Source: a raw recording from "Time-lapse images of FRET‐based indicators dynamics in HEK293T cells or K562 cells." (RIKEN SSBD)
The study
Clustered protocadherins are cell-surface adhesion proteins involved in neuronal self-recognition. Two populations of human HEK293T cells, carrying a FRET donor or acceptor in the protocadherin ectodomain, were mixed and imaged live 24 h later on a confocal microscope.

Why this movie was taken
It is one of a set of one-minute close-ups of single donor-acceptor contacts, collected to compare original with optimized linkers and matched with mismatched protocadherin pairs. Here the donor cell expresses mouse γB2 with mTurquoise2 in EC1; the acceptor cell expresses a γB2 chimera with EC2-EC3 from γA3 and Venus in EC5. Both lack the intracellular domain and have optimized linkers. Top, cyan: donor (405 nm excitation). Bottom, yellow: acceptor excited directly at 515 nm, not a FRET channel. Both show the same 27.6 x 7.2 µm field, one plane, 60 frames about 1.04 s apart (0 to 61.4 s). Between frames 10 (9.4 s) and 11 (10.5 s) a full-power 515 nm pulse was aimed at an undrawn 2.8 µm circle, about 84% from left and 37% from top of each panel. Lightly smoothed, enlarged 3x; fixed contrast per channel; no drift or fading correction.

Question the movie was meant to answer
Does donor brightness in the targeted spot change after the acceptor-bleaching pulse, or not, for this pair?

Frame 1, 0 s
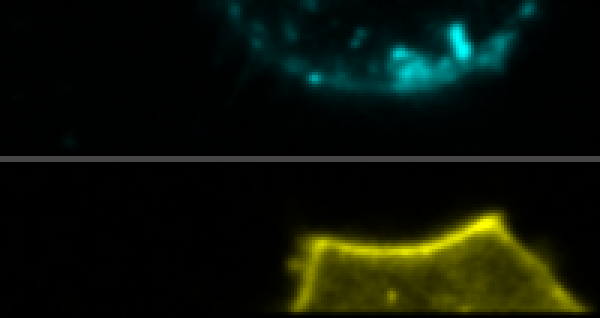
Two HEK293T cells meet here, each carrying a truncated protocadherin. In matched pairs, as known from other work, these proteins bind in trans as antiparallel dimers, with EC1 facing the partner's EC4 and EC2 facing EC3. That overlap should bring mTurquoise2 in EC1 near Venus in the partner's EC5, so Venus can drain donor energy by FRET. The acceptor's γA3 EC2-EC3 mismatches the γB2 donor, so trans binding should be weak or absent. Bleaching Venus will test this: bound donors should brighten as their quencher is lost, while unbound ones should not.

For now the cells are unperturbed. The donor cell's curved lower margin follows the acceptor cell's upper edge, so their membranes abut within optical resolution, which is far coarser than FRET range. Donor protein is uneven, with patches along the border and bright spots inside the margin, probably vesicles or membrane folds. Venus lines the acceptor membrane, most strongly along the facing edge and its pointed corner, with dimmer signal inside that is probably secretory-pathway protein. The enrichment could reflect adhesion, but also membrane folding or tilt, so it does not prove binding. The coming pulse targets this corner and the donor patch beside it.

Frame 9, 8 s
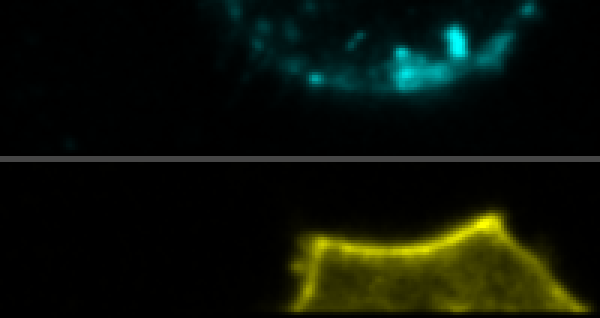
The contact holds steady while membrane and cargo keep moving inside it, which sets the pre-bleach baseline. The facing edges and the acceptor's pointed corner stay in place, so neither cell is retracting or spreading on this timescale.

Within the donor cell, the bright rod-shaped structure swings slightly more upright, and the large patch beside it reshapes, its signal gathering into a more compact bright spot. Small shifts of folds or vesicles through the single focal plane could explain both. No acceptor has been bleached yet, so these brightness changes cannot be read as dequenching. The donor patch at the target changes shape a little without a sustained rise.

In the acceptor cell, a Venus spot hops by up to about a micrometre between frames and works its way toward the contact until about 6 s, then turns back and is barely visible at 8 s. It is probably a transport vesicle moving back and forth while slipping out of focus, though more than one may be involved, and fusion is not shown. Venus still lines the corner, ready for the pulse.

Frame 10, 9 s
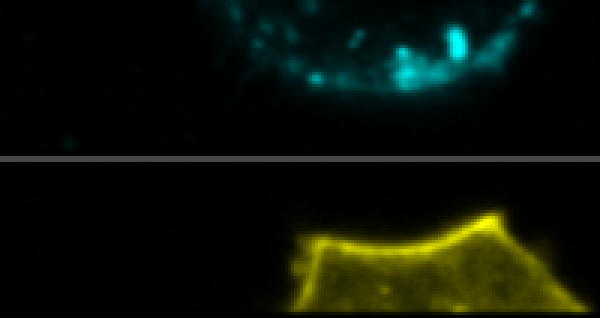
The contact is essentially unchanged in this last view before the pulse, so the bleach will hit a stable arrangement. Venus still lines the acceptor's facing membrane and is brightest at the pointed corner, and the donor patch opposite it keeps its shape and brightness. The rod and large patch inside the donor margin change no more than they do between neighbouring frames, which sets the level of fluctuation any real dequenching must exceed.

The one clear change is in the acceptor cell, where a small Venus spot becomes distinct again in the cytoplasm, nearly 2 µm back from the contact. It lies about half a micrometre deeper than the faint spot seen a second earlier, so it is probably the same vesicle, now retreating from the contact and coming back into focus. It is probably secretory or endocytic, and the channel cannot say which. It lies far from the target and should not affect the test. Nothing yet distinguishes bound from unbound donors.

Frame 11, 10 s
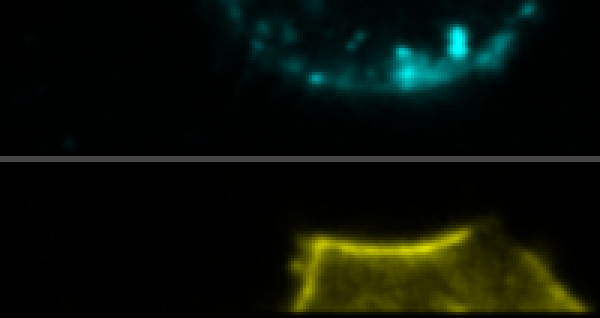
The pulse has destroyed Venus fluorescence at the acceptor cell's corner, removing close to nine-tenths of the potential FRET acceptor signal there. A faint outline of the corner persists, so the cell did not retract and the protein is probably still in place with its chromophore bleached. Along the facing membrane, Venus stops abruptly at the edge of the bleached stretch, so little unbleached protein has slid in yet; the dimmer pool just inside the corner also lost signal.

The donor patch opposite shows no clear rise above its baseline. Where it overlaps the lost Venus edge it is about 6% brighter than a second earlier, but that only returns it to its brightest pre-pulse level. Dequenching is effectively immediate once Venus is lost, so a substantial bound population should have brightened far more. This fits the expected EC2-EC3 mismatch, with few or no donors in trans dimers. A small bound fraction could still be hidden by unbound donor or fluctuation, and one frame cannot settle it. The rod's slight change lies just outside the target, so it is probably motion or focus.

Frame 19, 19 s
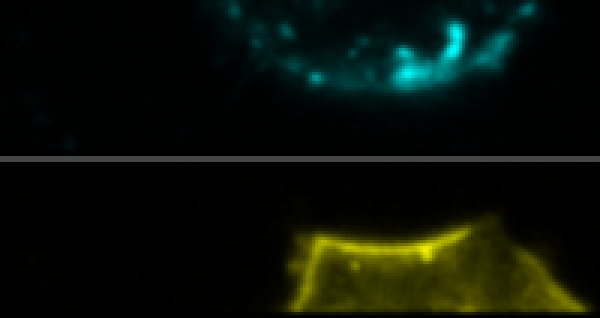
The donor patch facing the bleached corner still shows no sustained rise nine seconds after the pulse, which strengthens the reading that few or no donors there were bound closely enough to Venus for FRET. The test has stayed valid: the corner remains dim and the bright facing membrane still ends near the same point, so little fresh acceptor has returned. Venus may have crept slightly in from the far flank, but lateral exchange is slow. Without an intracellular domain, direct anchoring through that tail cannot be the reason; cis-clustering, crowding or membrane folding might be.

By 14 s, a bright Venus spot sits just inside the facing membrane, outside the bleached zone, and it stays there, sliding only about half a micrometre. It is probably a docked vesicle or a budding endocytic structure. A second, intermittent spot appears progressively farther from the bleached corner, probably a vesicle moving through focus. The donor rod tilts and bends outside the target, so it reports motion rather than dequenching.

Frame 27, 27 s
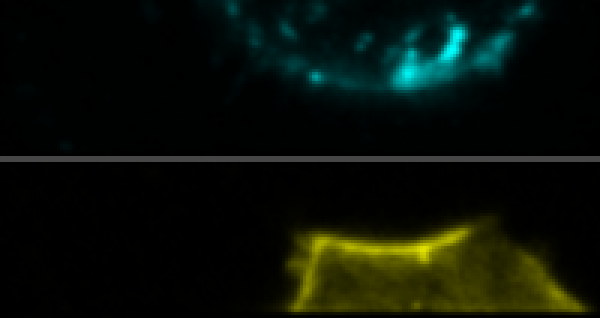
The donor patch facing the bleached corner still has not brightened, about 17 s after the pulse, while Venus there stays depleted. The patch's small shape changes stay within the usual frame-to-frame range, so this again argues against a substantial FRET-competent bound population, though a small one could be hidden. The bright facing membrane still ends near the same point, so lateral resupply of unbleached acceptor remains slow.

Membrane traffic continues in both cells. In the acceptor cell, a Venus spot, if it is one object, travels just over 3 µm in all, mostly parallel to the facing membrane and ending nearly 2 µm deeper: it moves quickly, lingers at 21 to 24 s, jumps about 1.6 µm within a second, and then moves on to the field edge. This stop-and-go motion suggests a vesicle carried by motors on microtubules. The spot beneath the facing membrane stays put, consistent with docking.

In the donor cell, the knob above the large patch merges into an upright column while the nearby rod bends slightly. Both lie outside the target, so membrane or vesicle remodelling, or focus shifts, explain them better than dequenching.

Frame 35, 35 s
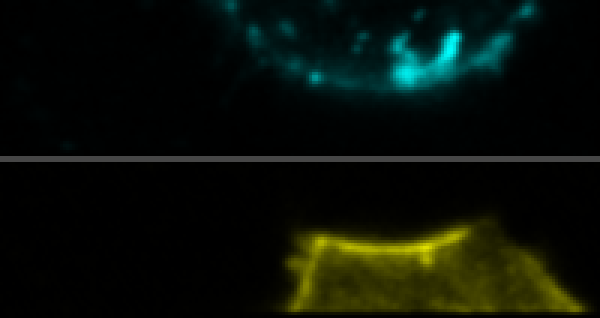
The donor patch facing the bleached corner still holds its brightness, about 25 s after the pulse, so this interval adds no sign of dequenching. The acceptor's facing membrane still loses its strong Venus signal near the same point and the corner stays dim, so resupply has not masked a response. The reading remains little or no FRET-competent trans binding, as expected for this mismatch.

The donor cell keeps remodelling beside the target. The column rising from the large patch becomes a bent branch whose upper end brightens from about 31 s, while the nearby rod shortens and then lengthens again. Flexible membrane folds or tubules crossing the focal plane would look like this; clustered vesicles are an alternative.

In the acceptor cell, the travelling Venus spot, which had reached the edge of the field, is lost by 28 s, probably because it moved out of view. The spot under the facing membrane remains attached as a short inward stub, so it could be a tubule or invagination as well as a docked vesicle.

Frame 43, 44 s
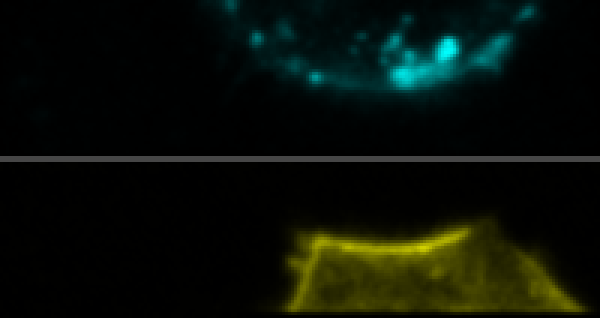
The donor patch facing the bleached corner still shows no sustained brightening, about 34 s after the pulse, and Venus there remains depleted. This adds no evidence for a sizeable FRET-competent bound population and fits the designed mismatch.

The clearest event is in the acceptor cell. The Venus stub stays attached beneath the facing membrane through 40 s, looks separated from it at 41 s, lies fainter and about half a micrometre deeper at 42 s, and is not distinct at 43 s. A spot in the same place at 44 s, about 1 µm inside, is probably the same object back in focus. Endocytic scission or undocking and inward transport of a vesicle would explain this; a tubule whose neck tilts out of focus would too, so loss of the connection is not proven.

In the donor cell, the rod contracts into a compact, bright body by 43 to 44 s, while the bent branch thins and breaks up into small spots. Tubules or folds retracting, fragmenting or turning through the focal plane could produce this. Since it lies outside the target, the rod's concentrated signal is not evidence of dequenching.

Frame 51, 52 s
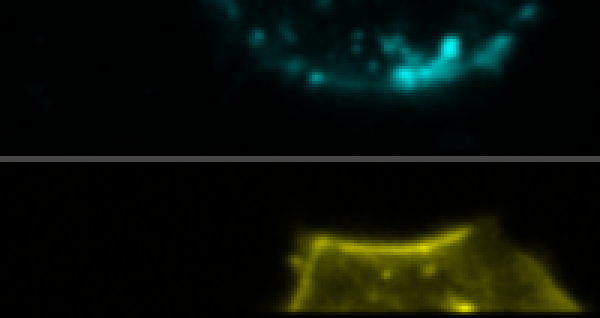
The donor patch facing the bleached corner still holds its brightness, about 42 s after the pulse, and Venus there remains depleted. The pair continues to give no sign of a substantial FRET-competent bound population.

The acceptor cell's internal Venus pool is now more active. The spot about 1 µm beneath the facing membrane becomes distinct and lingers, shifting only about half a micrometre, so it is probably a vesicle paused in the cortex rather than one heading straight inward. A larger, brighter body enters view at the field edge, deep in the cell, by 47 to 48 s and stays, possibly an endosome or secretory carrier. Smaller spots appear deep in the cell from 49 s; one, if it is the same object from 50 to 52 s, covers roughly 1 µm each second and nears the contact, fast enough to suggest motor-driven transport. None visibly resupplies the corner.

In the donor cell, the broken-up branch looks connected to the large patch again and the compact rod lengthens from 49 s. This weakens the case for lasting fragmentation and favours flexible folds or tubules turning through focus.

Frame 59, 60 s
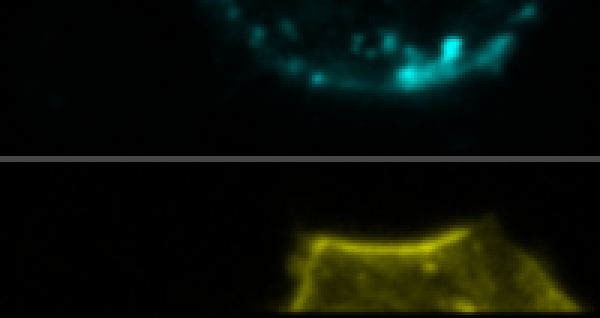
The contact nears the end of the recording without a dequenching response. About 50 s after the pulse, the donor patch facing the bleached corner keeps its brightness and Venus there remains depleted. This fits little FRET-competent trans binding, as designed, although too few closely apposed proteins at this spot would give the same result.

The bright Venus membrane still ends near the bleach border. Freely diffusing membrane proteins in other cells would usually blur such a border over micrometres in this time, so much of this pool is probably confined or slow-moving.

In the acceptor cell, the cortical spot stays paused, so it is probably tethered. A deeper spot appears intermittently, and the large body at the field edge dims by 59 to 60 s; both are probably moving through focus.

In the donor cell, the branch separates, arcs back toward its stump at 56 to 57 s, then separates again, while the rod lengthens and recompacts. This reversibility favours flexing folds or tubules over permanent scission.

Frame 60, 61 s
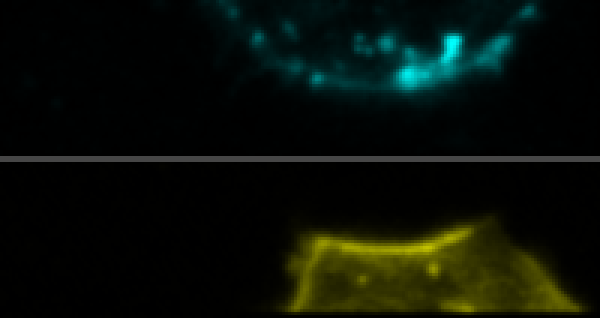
The recording ends with the donor patch facing the bleached corner no brighter than it was a second earlier, about 51 s after the pulse, and Venus there still depleted. For this contact the answer is no visible donor dequenching, as expected if the γA3 EC2-EC3 segment prevents matched trans binding. The assay itself can respond: in two matched γB2 contacts from the same set, donor in the target rose by about 40% at the pulse and stayed up. The result here cannot exclude a small bound fraction of a few percent in signal, particularly as slow donor fading could offset a slight rise. It also cannot separate failed recognition from poor apposition at this particular spot.

Membrane traffic continues in both cells. In the acceptor cell, the intermittent deep Venus spot becomes distinct again, probably a vesicle returning to focus, while the cortical spot shifts only about 0.2 µm, consistent with loose tethering. In the donor cell, the compact rod lengthens slightly toward the margin, another small flex or focus change outside the target.

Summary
Protocadherins on touching cells recognise each other by antiparallel EC1–EC4 trans binding, with EC2-EC3 setting much of the specificity (PMC5001838). Such binding would bring this pair's donor and acceptor within FRET range, and the γA3 EC2-EC3 segment should block the match. From 0 to 9 s, the donor cell's margin stayed against the Venus-rich edge and corner of the acceptor cell. At 10 s the pulse removed close to nine-tenths of the Venus signal at the corner, while a faint outline showed that the cell had not retracted. The facing donor patch showed no sustained brightening through 61 s, and the corner stayed depleted.

Membrane traffic continued. In the acceptor cell, a Venus stub beneath the facing membrane was present by 14 s, seemed to detach at 41 s and probably lingered as a spot about 1 µm inside from 44 s. Another spot moved along and away from the contact with pauses around 19–27 s. In the donor cell, rods and branches outside the target bent, shortened and re-extended, probably as flexible folds or tubules.

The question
No: donor brightness in the targeted spot did not change detectably after the pulse. Where donor overlaps the bleached Venus, the five frames after the pulse average about 1% above the five before, within the fluctuation elsewhere in the movie (up to about 3%). A 6% rise in the first frame only regained the baseline maximum and was gone within about 3 s, though Venus stayed bleached; no delayed rise followed. The same comparison in two matched γB2 contacts gives an immediate, lasting rise of about 40%, so a matched-sized response would have been obvious. Two other contacts of this mismatched pair rose by only about 3–5%. For binding, the answer is partial: absent or weak trans recognition fits best, but a small bound fraction, gradual donor fading or poor membrane apposition at this spot cannot be excluded.

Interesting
1. The bleach border on the facing membrane stayed within about 0.1 µm from 10 to 61 s. The border on the acceptor's flank, with no donor opposite in this plane, moved about as little, and borders in two matched contacts also held. Slow resupply therefore need not come from trans binding, matched or not; cis-assembly, crowding or folding may matter. Slow resupply is fairly certain; its cause is not. FRAP of cis-interaction mutants and of an unrelated membrane protein in the same cells would test this.

2. Venus is about 1.4 to 1.7 times brighter along the facing edge than along the acceptor's free edges, although this pair shows no detectable FRET response. Enrichment at a border is therefore not proof of trans binding; folds or membrane tilt could produce it. Donor is patchy here but runs more evenly along the border in two other contacts of this pair, so patchiness is not a sign of mismatch either. Confidence is moderate for the enrichment and low for its cause. Z-stacks with a neutral membrane marker would help.

3. The Venus stub stayed attached to the facing membrane until 40 s, then seemed to separate and move about half a micrometre inward within a second. It could be endocytic budding, a docked vesicle leaving or a tubule tilting out of focus. Confidence in scission is low. Faster volumetric imaging with surface-only labelling, clathrin or dynamin markers and dynamin inhibition could distinguish these.

